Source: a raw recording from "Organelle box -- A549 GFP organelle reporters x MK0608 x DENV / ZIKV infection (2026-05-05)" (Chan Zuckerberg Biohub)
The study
Live A549 human lung adenocarcinoma cells carrying one GFP organelle marker and one mCherry virus reporter are imaged with or without dengue or Zika virus, and with MK-0608 (an inhibitor of viral genome replication) or its solvent DMSO.

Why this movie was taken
It is one of 16 fields of well B3, uninfected with 30 µM MK-0608, a control for the drug without virus; well B2 is uninfected with DMSO. Nobody chose it for what it shows. Top left: GFP-SEC61B (endoplasmic reticulum), maximum projection that may not span the whole cell depth. Top right: label-free phase, one plane. Bottom left: mCherry pAL40, a dengue infection sensor; from general knowledge, such sensors are anchored in the endoplasmic reticulum and move to the nucleus when cut by viral protease. Bottom right: merge, GFP green, mCherry magenta. Spinning-disk confocal; 4 frames at 0, 6, 12 and 18 h after the first frame; 0.353 µm per pixel. Fixed contrast, gamma 0.7; bright parts can saturate. Bleaching, drift and focus are uncorrected. Cells can move, divide or detach unseen between frames; fields may overlap.

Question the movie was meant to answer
Without virus but with the drug, how do the endoplasmic reticulum marker, the sensor's brightness and location, and the cells' number and shape compare over 18 h, and do they differ from DMSO wells?

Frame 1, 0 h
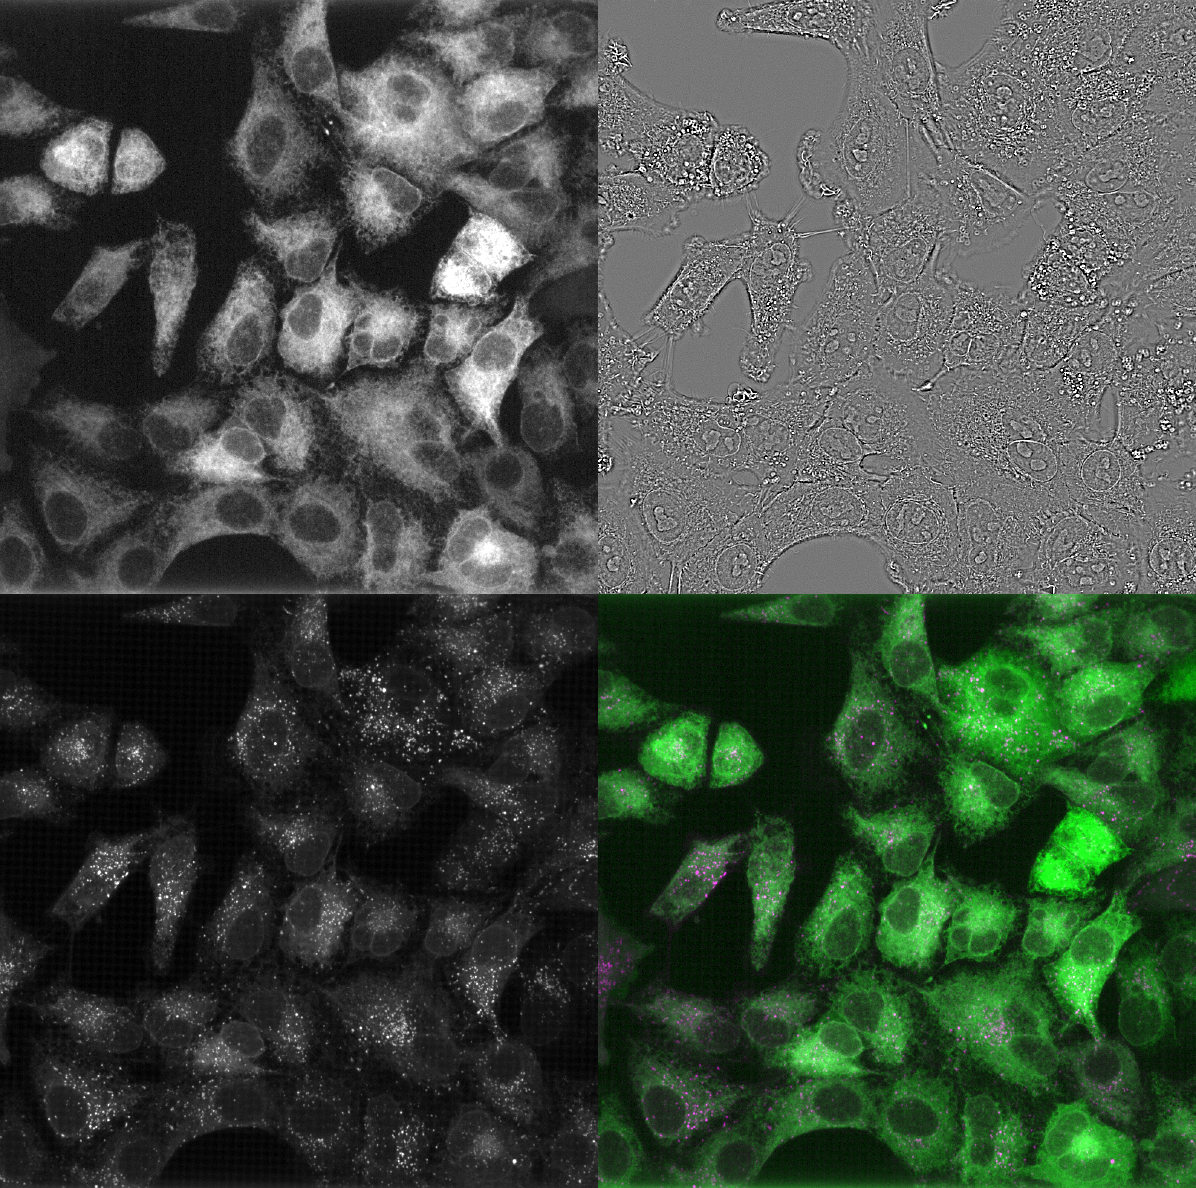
These A549 cells make secretory and membrane proteins at the endoplasmic reticulum, where SEC61B is a subunit of the translocon channel. The reticulum is continuous with the nuclear envelope, so GFP-SEC61B outlines the nuclei and thins into a lacy network toward the cell edges. Dengue normally remodels this membrane and cuts its polyprotein there; a cut sensor should release mCherry into the nucleus, as a similar reporter does (PMC9640912). MK-0608 is a nucleoside analogue aimed at the viral RNA polymerase, so with no virus present this well asks whether the drug alone disturbs the reticulum, the sensor or growth.

At the first time point the sensor looks uncut: nuclei are not empty of signal but stay dimmer than the reticulum around them, at about 60% of its level, while many bright puncta crowd beside the nuclei. The puncta are probably sensor delivered to lysosomes, where mCherry persists (PMC3931630), though aggregates are possible. SEC61B level varies widely between neighbours, as expected for unequal reporter expression, and a few cells at the left edge carry sensor puncta with little GFP.

The cells are spread and attached, with clear nucleoli in phase and open space left to grow into. Several already hold two or more nuclei or nuclear lobes. Two compact cells facing each other across a straight, ER-poor border could be daughters. Nothing here yet suggests toxicity, but time since dosing is unknown.

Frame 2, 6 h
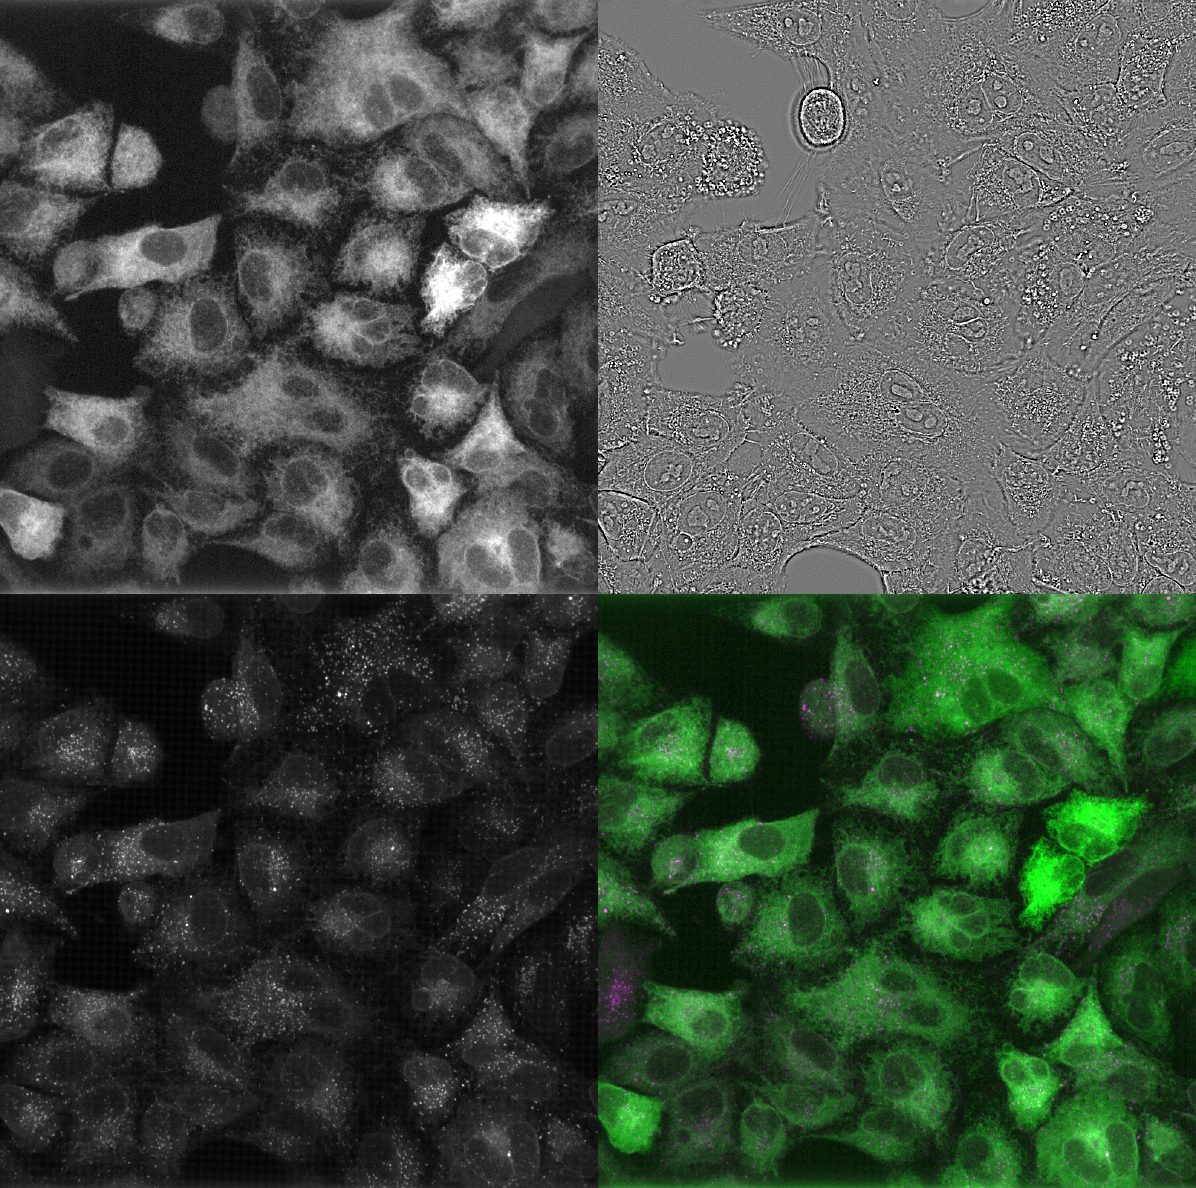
Uninfected A549 cells keep spreading and migrating under MK-0608: flattened cells now occupy much of the central clearing, and the gap at the bottom edge has narrowed. One cell near the top has rounded up, with thin retraction fibres still tethering it to the substrate. Its smooth outline and missing SEC61B nuclear rim suggest mitosis, though no chromosomes are visible and detachment is possible. Two small, granular rounded cells by the left clearing could be dividing, poorly attached or stressed.

The endoplasmic reticulum stays lacy and continuous with sharp nuclear rims, so the drug has not grossly remodelled it. The two brightest SEC61B cells have opened out and partly separated. The facing pair still meets at a straight, ER-poor border where phase shows the cells touching; their being daughters remains unproven.

Nuclei still show no sensor accumulation, consistent with no cleavage. The brightest puncta have lost about a third of their intensity, while the diffuse reticular signal barely changes and the puncta stay as sharp. That argues against focus loss and fits turnover of the punctate pool, perhaps with some bleaching; the frames do not tell a drug effect from ordinary turnover.

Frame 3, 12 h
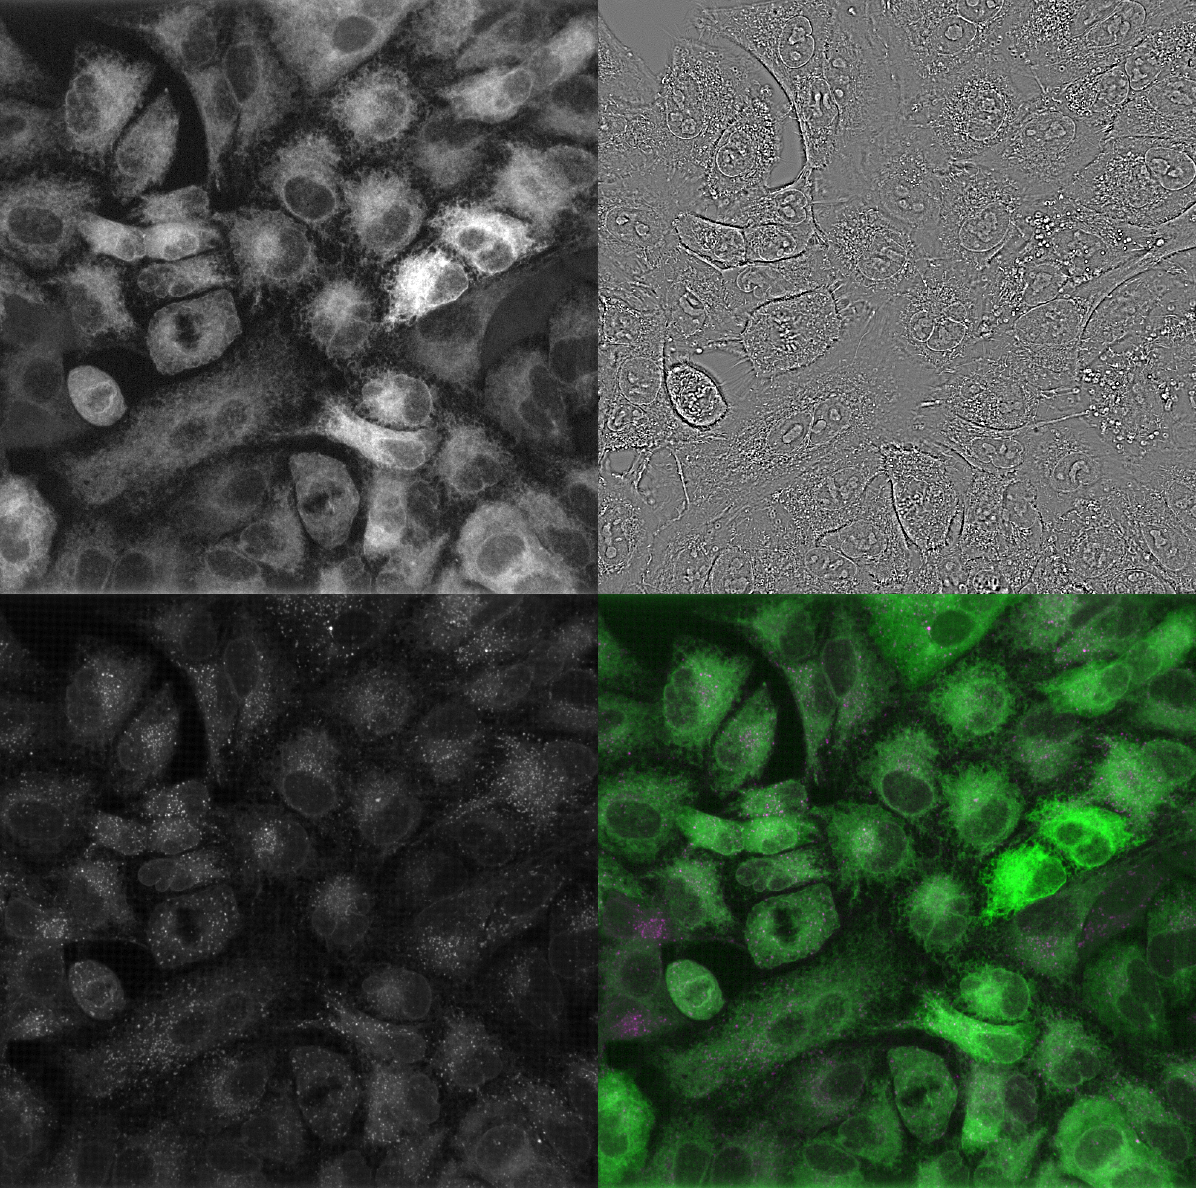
Uninfected A549 cells are clearly cycling under MK-0608. Two cells, one at the former left clearing and one near the bottom, have lost their SEC61B nuclear rims. In each, the endoplasmic reticulum surrounds a dark central zone, as expected when the spindle and chromosomes occupy a membrane-free space (PMC9066052). In the first, phase resolves a bar of condensed chromosomes, so it is probably at metaphase. Both stay fairly broad and angular rather than rounding fully. A newly rounded, brightly refractile cell at the left still has a crumpled SEC61B rim around its nucleus, and phase shows thread-like dense contents inside; late prophase is likely, though stress is possible.

The rounded cell near the top is gone; dim elongated cells now lie there, so it probably respread or divided. Compact cells are stacked near the former left clearing, including a SEC61B-matched pair, probably daughters of an unseen division. Spreading cells have filled most of that clearing.

Interphase reticulum remains lacy, and interphase nuclei stay dimmer in sensor than the surrounding reticulum, consistent with no cleavage. The puncta dim further, the brightest to about half their 0 h level; in the two mitotic cells they are scattered through the cytoplasm instead of clustering beside a nucleus.

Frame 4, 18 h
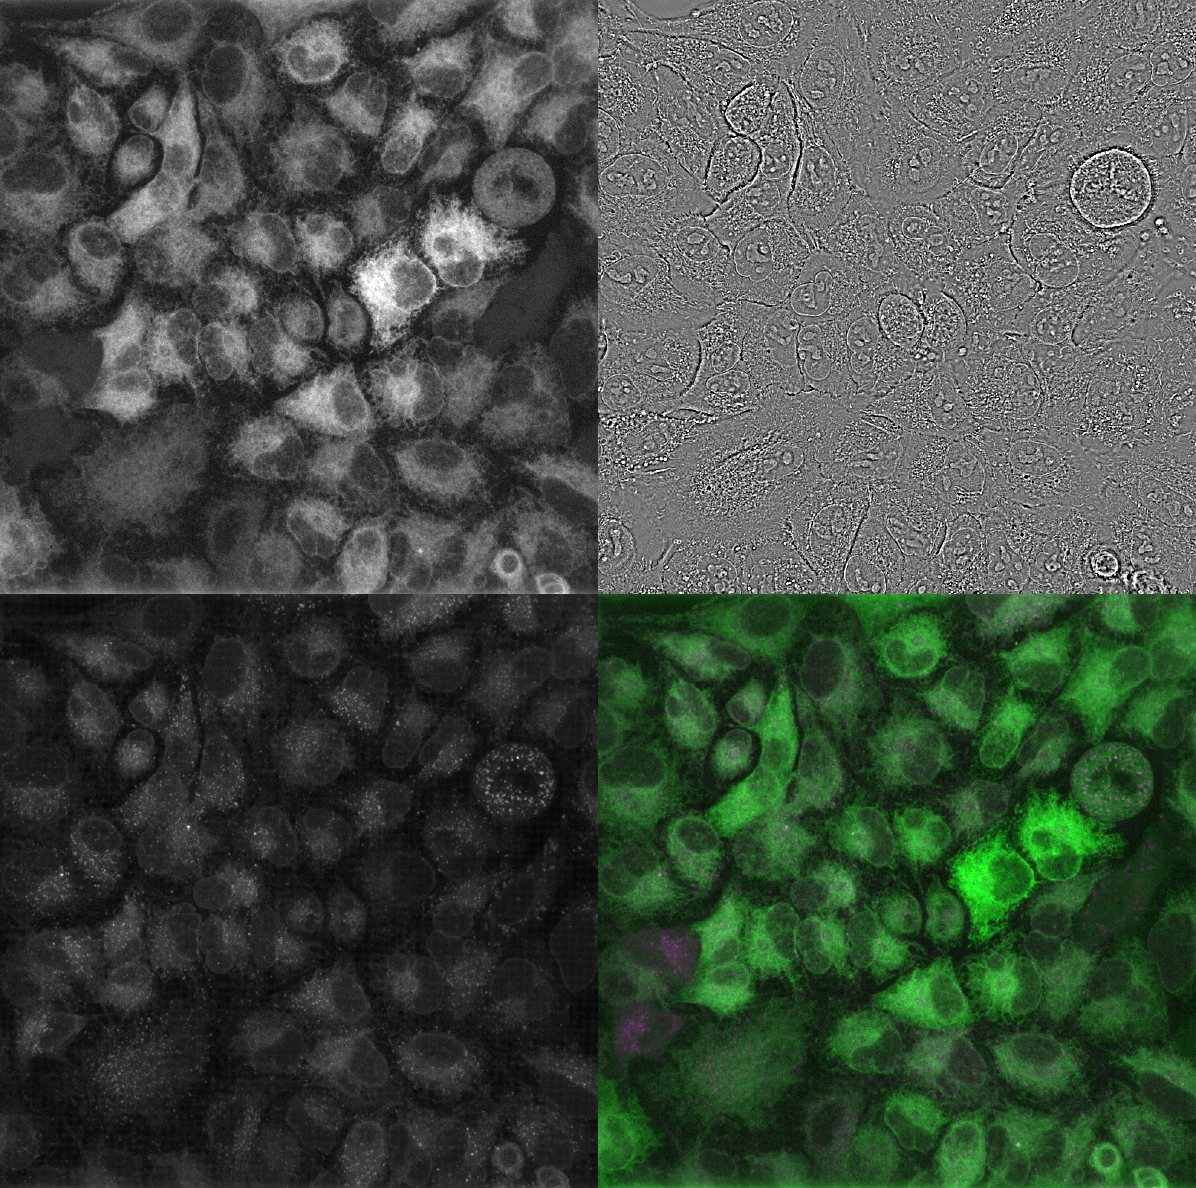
A549 cells have kept dividing under MK-0608 and now nearly close the sheet, with many compact cells where spread ones lay. Both mitotic cells from 12 h have gone from their places. A SEC61B-matched pair lies near the former bright rounded cell and probably came from its division. Two small facing cells near the centre have already rebuilt nuclear rims, so they are probably recent daughters too. A third compact pair, matched in SEC61B, lies where the right-hand cell of the old facing pair was and may be its daughters.

Beside the brightest pair, a large cell has rounded fully to about 28 µm, its endoplasmic reticulum surrounding an irregular dark zone. Phase shows condensed chromosomes there in three arms, so a multipolar spindle is likely. Its sensor puncta encircle that zone and look brighter, probably because rounding stacks them within the projection. Near the lower right corner, small round SEC61B-rimmed bodies with refractile contents are probably dying cells or fragments, so some loss occurs.

Interphase reticulum stays lacy and nuclei still show no sensor accumulation, so nothing suggests cleavage over 18 h. Elsewhere the brightest puncta have fallen to about a third of their 0 h level, although the diffuse reticular signal is nearly unchanged. Slower growth or mild drug effects can be judged only against DMSO.

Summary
A549 cells fold and insert secretory and membrane proteins at the endoplasmic reticulum. GFP-SEC61B marks this membrane, and the mCherry sensor should reach the nucleus only after viral protease cuts it. At 0 h, spread cells leave open gaps; SEC61B outlines nuclei and a lacy network, while the sensor forms bright puncta beside dimmer nuclei. By 6 h, cells have moved into the central clearing, and one near the top has rounded, perhaps for mitosis. At 12 h, two cells lack SEC61B nuclear rims and their reticulum surrounds a dark central zone, one with a visible bar of condensed chromosomes; a third, rounded cell still has its rim and may be in prophase. By 18 h, compact cells nearly close the sheet, probable daughters have nuclear rims, and a large rounded cell holds a three-armed chromosome mass. A few probable dying cells or fragments lie near the lower right corner. Thus uninfected cells kept migrating and entering mitosis under MK-0608, and interphase reticulum kept its organisation while most puncta dimmed.

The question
Largely answered for gross effects. With the drug and no virus, SEC61B keeps its network and nuclear rims in interphase cells in all four frames, with large but persistent differences between cells. The sensor does not build up in interphase nuclei, which stay near 60% of the surrounding reticular level throughout. Cells rise from about 45 to nearly 70 by eye and become smaller and more crowded, although migration contributes and none were tracked. Loss looks limited, but detached cells would be missed.

Three DMSO fields look alike in these respects: lacy reticulum, nuclei generally dimmer than the reticulum, mitotic cells, multilobed nuclei and filling of gaps. The brightest puncta are the exception. They fall by about 64% over 18 h here, by 31 to 38% in two other drug fields and by 10 to 33% in the DMSO fields. Unchanged sharpness and a steady diffuse signal argue against focus and make bleaching alone unlikely; turnover or dilution by growth could contribute. This field is unusual even in its own well, fields may overlap and starting density differs, so one well of each kind cannot show a drug effect on puncta or a small change in growth.

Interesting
1. Several cells carry two or more nuclei or nuclear lobes, including a large flat one near the centre at 6 h, and the rounded cell at 18 h has a three-armed chromosome mass in phase. This could mean failed cytokinesis followed by multipolar mitosis, common in cancer lines; DMSO cells also have multiple or lobed nuclei, so the drug is not needed to explain them. Confidence is high for multiple or lobed nuclei and moderate for multipolarity. DNA and centrosome labelling, filmed every few minutes with and without drug, would test it.

2. Sensor puncta cluster beside interphase nuclei but scatter in mitotic cells, as lysosomes might; mCherry is known to persist there (PMC3931630). The redistribution is fairly certain, the identity is not. A lysosomal dye or LAMP1 staining would tell lysosomes from aggregates.

3. Neighbouring cells keep contrasting reporter levels: the bright SEC61B pair lasts 18 h without matching sensor brightness, and sensor-bearing, GFP-poor cells persist at the left. Separate, heritable integration or silencing of the reporters is plausible, with moderate confidence. Lineage tracking and sorted clones would test it.

